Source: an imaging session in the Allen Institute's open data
# Upper-layer visual cortex answers a stronger stimulus with different cells, not more activity

Make a striped pattern sixteen times stronger and the visual cortex might be expected to work harder. In the patch of mouse cortex described here, apart from a brief opening burst, it did not. Excitatory neurons together were only modestly more active in front of moving stripes than on an empty grey screen, and no more active for bold stripes than for very faint ones. What the stimulus changed was which cells fired. One set dominated the grey screen and the faintest patterns, another took over as contrast rose, and a small group of mostly silent cells took over when the stripes moved fast. Total activity changed far more with the mouse's behaviour, nearly tripling when it shuffled on its running disc.

## The circuit and the experiment

Layer 2/3 of primary visual cortex receives visual signals largely from layer 4 and passes its own version on to deeper layers and other cortical areas. Its excitatory pyramidal cells are held in check by several kinds of inhibitory neuron. Among them, somatostatin (SST) neurons inhibit the pyramidal cells, and VIP neurons inhibit the SST neurons. Earlier work found that VIP neurons respond to faint gratings, that SST neurons respond to strong ones, and that layer 2/3 pyramidal cells, unlike deeper ones, together respond more to low contrast than to high (Millman et al., 2020, eLife). No inhibitory cell was recorded here, so every statement below about inhibition is an inference.

The mouse was a 103-day-old female whose Cux2-lineage excitatory neurons made the calcium indicator GCaMP6f. Six planes, nominally 180 to 280 µm deep and 400 µm wide, were imaged for 63 minutes. Counting only once the cells that appeared in more than one plane left 432 neurons. Of these, 320 gave at least ten clear calcium transients, the brief rises in fluorescence that mark bursts of spikes. They are the population described here. "Activity" means the summed size of these transients, after removing the glow of the surrounding axons and dendrites (the neuropil). It gives most weight to cells with large bursts.

The mouse stood head-fixed on a disc, with no task. It saw 1,094 gratings, each drifting for two seconds in one of eight directions, with one-second gaps. Two blocks varied contrast from 5% to 80% at a slow drift of one cycle per second (1 Hz). They alternated with two blocks that varied drift rate from 1 to 15 Hz at 80% contrast. Six minutes of grey screen fell in the middle. Three quarters of the active cells (239) distinguished among the gratings.

## 1. Contrast hands activity from one set of cells to the next

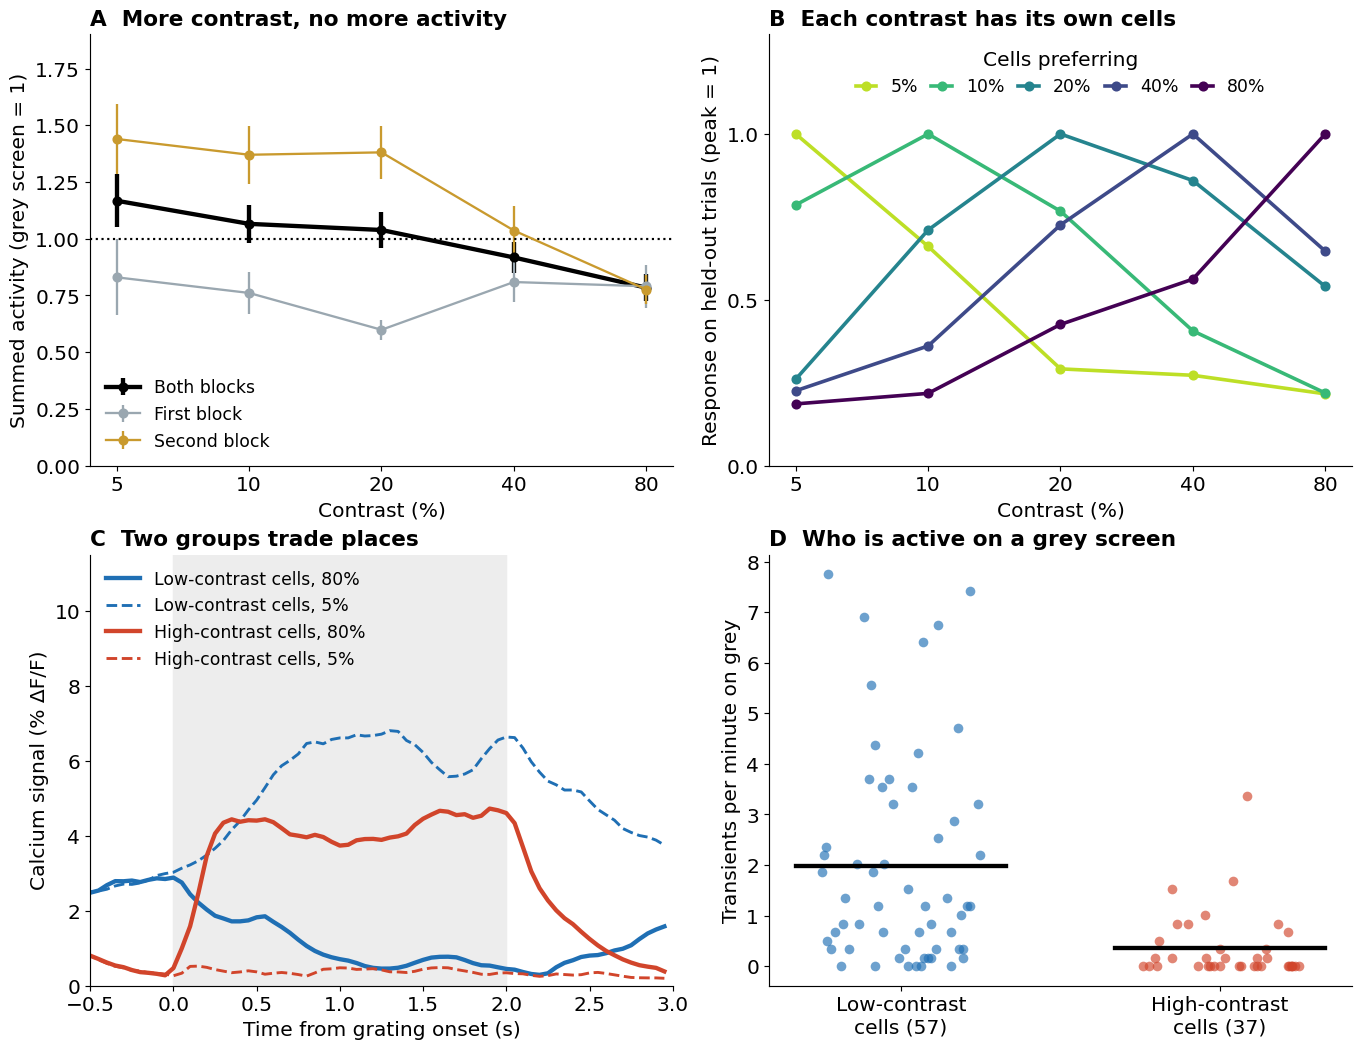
With activity on the long grey screen set to 1, the population gave 1.17, 1.07, 1.04, 0.92 and 0.78 as contrast doubled step by step from 5% to 80% (panel A). The decline came from the second contrast block, where activity fell from 1.44 to 0.78. In the first block the curve was flat. The firm result is therefore that activity over the whole two seconds did not rise with contrast. The opening burst did: in the first 0.4 s, strong gratings started about 60% more transients than the faintest.

The average over all gratings was 1.02, but the 26 blank trials mixed among them gave only 0.74. Against these better-matched blanks, the gratings added about 40%.

Beneath this steady total, the cells took turns. The 192 neurons tuned in the contrast blocks spread their preferences almost evenly over the five contrasts, with 38, 35, 38, 35 and 46 cells from faintest to strongest. The preferences were broad, but held on trials not used to find them (panel B). Cells preferring 20%, for example, gave about a quarter of their best response at 5% and about half at 80%. Contrast preference also carried over between the two blocks, which began 34 minutes apart (correlation 0.70).

Activity fell significantly with contrast in 57 cells (18%) and rose in 37 (12%). I call these low-contrast and high-contrast cells, although they are probably the two ends of a continuum. They were intermingled, with no detectable clustering or difference in depth. With only still trials, the counts were 42 and 25. The neuropil also dims with contrast, but it does not explain the low-contrast cells: even their very large transients, far beyond any contamination, dropped from 6.0% of trials at the lowest contrast to 0.7% at the highest.

The likely mechanism is inhibition that, after a short delay, grows with contrast at least as fast as excitation does. Each cell would fire over the range in which its own excitation stays ahead. This fits the switch from VIP to SST activity reported in other mice. The gratings presumably filled the screen, so suppression from the surrounding visual field may contribute, and small patches might give a different result.

## 2. Spontaneous activity belongs mostly to the low-contrast cells

A cell's contrast preference predicted what it did with nothing to look at. On the grey screen, low-contrast cells averaged 2.0 transients per minute and high-contrast cells 0.35 (panel D). Twenty of the 37 high-contrast cells gave none in six minutes. The low-contrast cells, under a fifth of the population, supplied about 40% of the transients on grey and 61% of the activity, two thirds of that from just ten cells. They were no livelier overall than high-contrast cells, typically giving 79 transients in the session against 90.

Strong gratings shut this background down (panel C). At 80% contrast the low-contrast cells fell to 16% of their grey-screen level. They fell to 25% when the same grating appeared in the drift-rate blocks, which played no part in choosing them. High-contrast cells meanwhile rose to 13 times their own very low resting level. Across the population and all drift rates, 80% gratings suppressed about a quarter of the cells relative to the long grey screen and excited about as many. Slow gratings alone suppressed about 15%, or 5% when judged against the short gaps between gratings.

Part of this link is built in, because only a cell that is active at rest can be seen to be suppressed. But most low-contrast cells also had a positive message. Thirty-five of the 57 were tuned for direction at 5–10% contrast, and the group's best gratings drove it to 3.7 times its grey level on held-out trials. Motion at right angles gave about 20% of that, no more than the background. The response built up slowly, reaching half its peak about 0.35 s after a 5% grating appeared, against about 0.1 s for high-contrast cells at 80%. That delay goes largely with the stimulus, since other tuned cells also slowed as contrast fell.

A plausible reading is that many low-contrast cells sit close to threshold while inhibition is weak. Background input then makes them fire on grey, and a slight visual push is enough to bias them. High-contrast cells would sit far from threshold and need strong, well-matched input. If so, spontaneous activity in this layer is a poor sample of the cells that respond to a bold stimulus.

## 3. Some low-contrast cells respond best to high contrast, if it moves fast

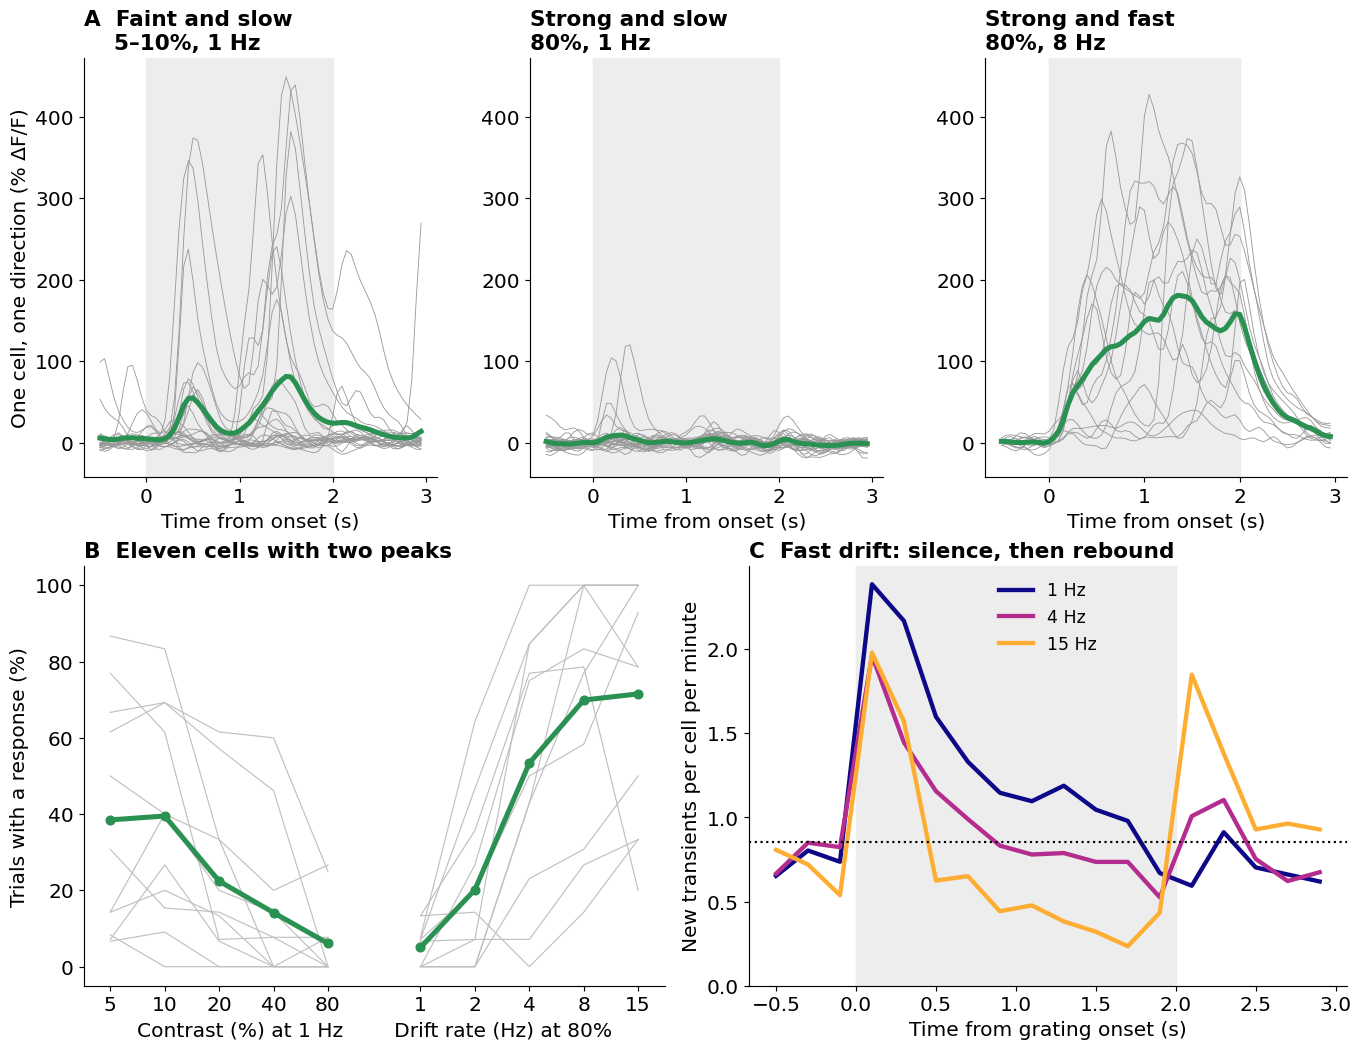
The most unexpected cells had two separate peaks. Eleven neurons preferred low contrast when the stripes drifted slowly, yet also responded vigorously to 80% contrast when the stripes drifted fast. Panel A shows one of them, with single trials in grey and the mean in green.

In their preferred direction, these cells responded on 39% of faint slow trials, 6% of strong slow trials and 71% of strong fast trials at 8–15 Hz (panel B). The fast response was typically six times the faint one. The two peaks were measured in different blocks, yet the best direction was identical in seven cells and within 45° in ten. That argues against two unrelated cells blurred into one. Unlike most low-contrast cells, they were nearly silent on grey, typically giving one transient in six minutes.

These eleven were picked for the pattern, and most cells that preferred fast drift did not share it. Still, low-contrast cells were about twice as common among the fast-preferring cells (11 of 31) as among the rest (46 of 289).

For these neurons, "preferring low contrast" is a property of one stimulus condition and not a fixed trait. My guess is that they receive sensitive, direction-selective excitation over a wide range of speeds, together with inhibition that is recruited best by strong, slow patterns. Either fading the pattern or speeding it up would let the excitation through. The idea predicts that their inhibitory inputs prefer slow drift. Faint fast gratings, the missing condition, were never shown.

## 4. Fast motion gives the layer to a few cells, and a few others fire when it ends

Drift rate hardly changed the total, which was 0.97 of the grey level at 1 Hz and 1.12 at 15 Hz, although the number of transients halved. It changed the distribution drastically. The 31 fast-preferring cells supplied 8% of the activity at 1 Hz and 90% at 15 Hz, where the stripes move at 375 degrees per second. The other 289 cells fell to about 15% of their grey-screen level.

Just five neurons produced 52% of all activity at 15 Hz, and one alone gave about a quarter. When the top five were chosen in one block and measured in the other, their share was still 44–49%, against 16–25% at 1 Hz. Those five were almost silent on grey. They gave only about one in seven of the transients at 15 Hz, and the indicator exaggerates long bursts, so their share of spikes is probably under half.

The end of a fast grating was itself an event (panel C). After an opening burst, mostly from the fast-preferring cells, new transients during a 15 Hz grating dwindled to about 0.3 per cell per minute. In the 0.4 s after it vanished, the rate jumped to 1.64, about twice the grey-screen rate of 0.85. After a 1 Hz grating there was no jump: the rate went from 0.96 to 0.75. The rebound grew with drift rate, in both blocks and in still trials. Summed activity only recovered to near the grey level.

The overshoot belonged to about twenty cells, roughly half of them low-contrast cells. Picked in one block, they rebounded to about nine times their grey rate in the other. The rest of the population simply returned to its grey rate.

Fast stripes thus appear to suppress most cells that are active at rest, since merely failing to drive them would leave their grey-screen activity intact. Suppression and rebound could reflect local inhibition and release from it, or be inherited from the retina or thalamus. Neurons in this area are known to respond when a drifting grating halts (Muzzu and Saleem, 2021, Cell Reports).

## 5. Rare, large events make a code that eight good cells can carry

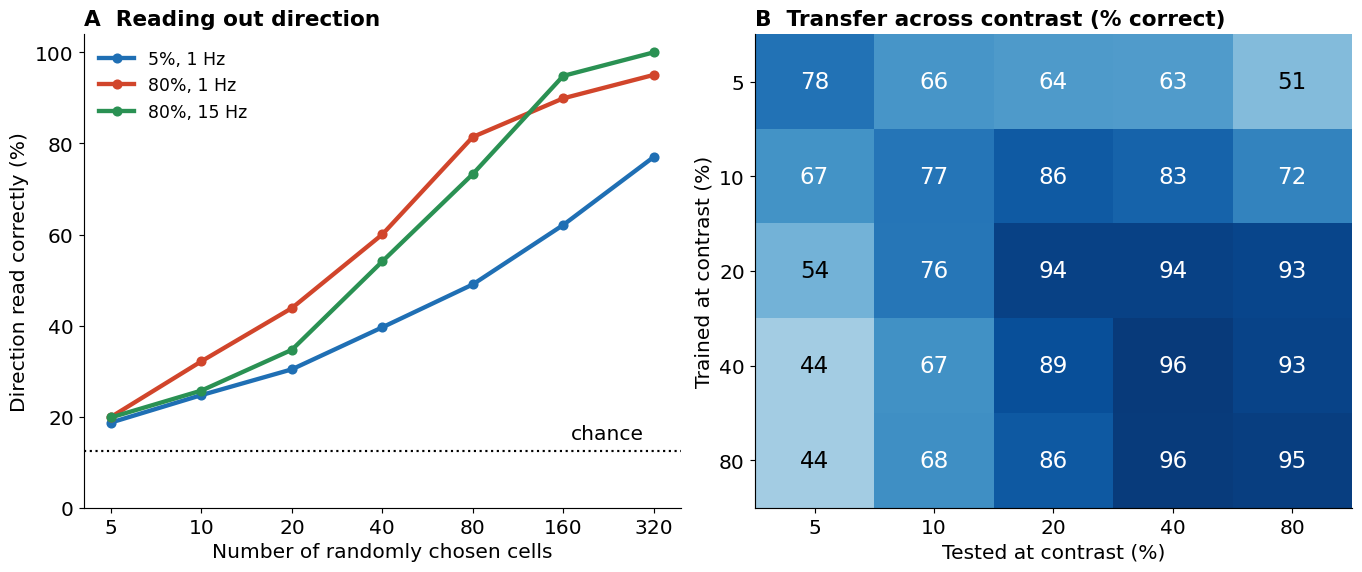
The median active cell gave 0.73 transients per minute and spent 1.2% of the hour in one. A typical transient lasted 0.9 s and raised fluorescence by 58%, while one in twenty raised it by more than 290%. The most active tenth of the cells produced 53% of the signal. During an average grating only 3.5% of the cells, about eleven, began a transient. The typical high-contrast cell answered its best stimulus on 87% of held-out trials, and the typical low-contrast cell on only 34%.

Even so, a simple weighted readout of the population named the direction of a strong slow grating on 95% of held-out trials, where chance is 12.5% (panel A). It scored 100% at 15 Hz, when most cells were quiet, and about 78% at 5% contrast. Eighty random cells gave 81% for strong slow gratings. Eight cells, chosen on separate trials as the best for each direction, gave 91%. Faint gratings needed more pooling: 80 random cells reached 49% and the best eight reached 62%.

The handover between cells has a cost. A readout trained at 80% contrast scored 44% at 5% (panel B), or about 60% with a more favourable weighting of the cells. It transferred well between 20% and 80%. Low-contrast cells alone read faint gratings far better than high-contrast cells did (66% against 25%). For strong gratings the order reversed (42% against 91%). Cells tuned at both extremes mostly kept the same best direction (19 of 22), so the loss probably comes from a change of membership.

The handover also carries information. The pattern of active cells told 5% from 80% contrast on 96% of trials, whereas the average level of activity managed 59%. A downstream neuron could learn contrast from which inputs are active. To know direction at every contrast, it could pool similarly tuned cells from several contrast ranges: one readout trained on all five contrasts did as well as five separate ones.

## 6. A small shuffle outweighs a sixteenfold change in contrast

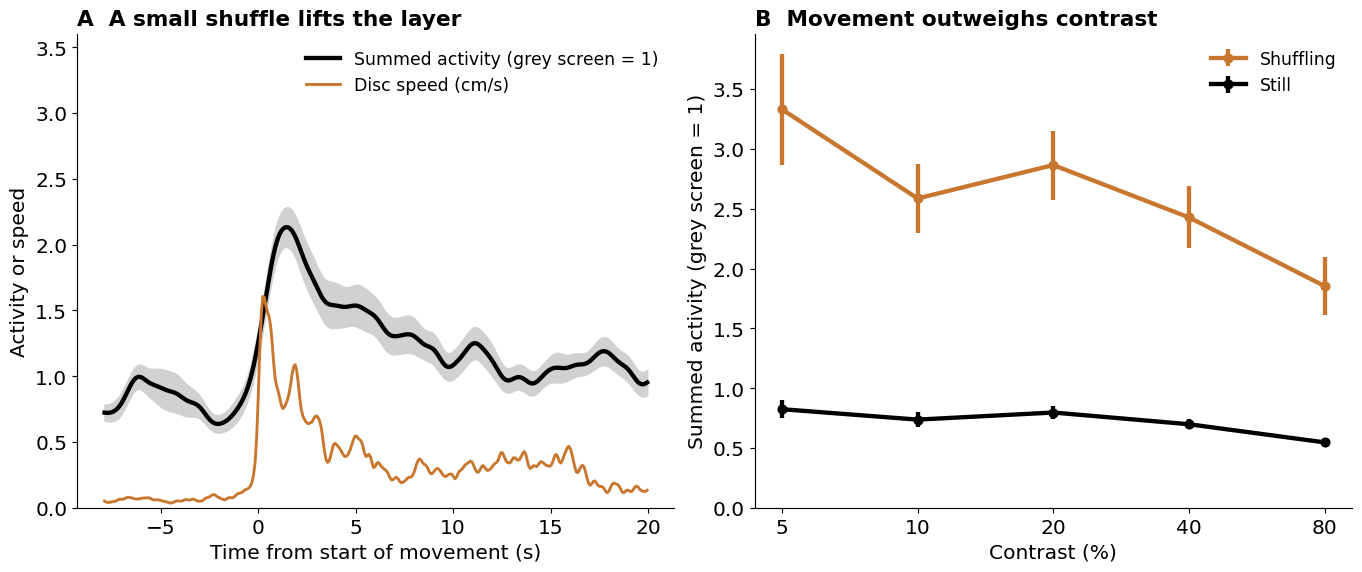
This mouse never ran. It made brief shuffles, on balance backwards, that moved the disc faster than 0.5 cm/s for 7% of the session. Yet in the 94 trials with such movement, typically about 1 cm/s, the population was 2.9 times as active as in still trials with the same gratings. Sliding the movement record out of register gave ratios of only about 0.8 to 1.25. Transients became about 1.5 times as frequent, and also larger. The median cell doubled its activity. Movement went with a rise in 119 cells and a fall in 22, where chance would give about eight of each.

Across 57 bouts, activity peaked 1.4 s after movement began and had largely subsided by 10 s (panel A). It nearly tripled during movement on the grey screen too. Brain motion is an unlikely cause, since large upward deflections during movement were over a hundred times as common as downward ones.

The rise appeared at every contrast (panel B). It was nearly fourfold for faint gratings, threefold for strong slow ones and 1.5-fold for fast ones. Responses to each cell's best stimuli doubled, while responses to the rest more than tripled. The low-contrast group as a whole gained more than the high-contrast group (4.0-fold against 1.8-fold). That difference, like the advantage of faint over strong slow gratings, came from a minority of cells: the median cell in each group roughly doubled.

State may explain why the two contrast blocks differed. The mouse moved during 11% of the second block and 6% of the first, although the second block's decline with contrast remained in its still trials. When the mouse had been still for over 30 s, faint and strong gratings gave nearly equal activity (0.47 and 0.51 of the grey level). Most of those trials came early in the session, so state and elapsed time cannot be fully separated.

The shuffles probably mark surges of arousal that bring many cells closer to threshold, although no pupil measurement was available to confirm this. Relief from inhibition through VIP neurons is one candidate. It is unlikely to be the whole story, since locomotion also excites SST and other inhibitory neurons during visual stimulation (Pakan et al., 2016, eLife).

## 7. The population favours horizontal motion, in both directions

Leaving out movement trials, horizontal motion drove 2.2 times as much activity as vertical motion (95% interval across cells, 1.2 to 3.8), or 1.3 times with every cell weighted equally. The bias was most widely shared at 5% contrast, where it was threefold and 140 cells favoured horizontal motion against 72 favouring vertical. Strong slow gratings also showed it, at 2.4-fold. It may reflect uneven direction signals arriving from earlier in the visual pathway.

Millman and colleagues reported a slight preference for front-to-back motion at low contrast in this same class of cell. Here, assuming the same screen layout, the summed response leaned that way by a factor of 1.3, but the cells split evenly: 85 favoured front-to-back and 84 back-to-front. One animal can neither confirm nor exclude so slight a bias.

## What this session adds

Low-contrast preference in layer 2/3 was already known. This one patch, in one quiet mouse, shows how it fits with the layer's other behaviour. The cells that prefer faint patterns are suppressed by bold slow ones, and some of them produce most of the spontaneous activity. A few others, almost silent at rest, turn out to be strong detectors of fast motion. Throughout, the stimulus mainly decided which cells were active, while the amount of activity mainly followed the animal's state. Whether these groups are molecular cell types, or similar cells with different balances of excitation and inhibition, remains open.

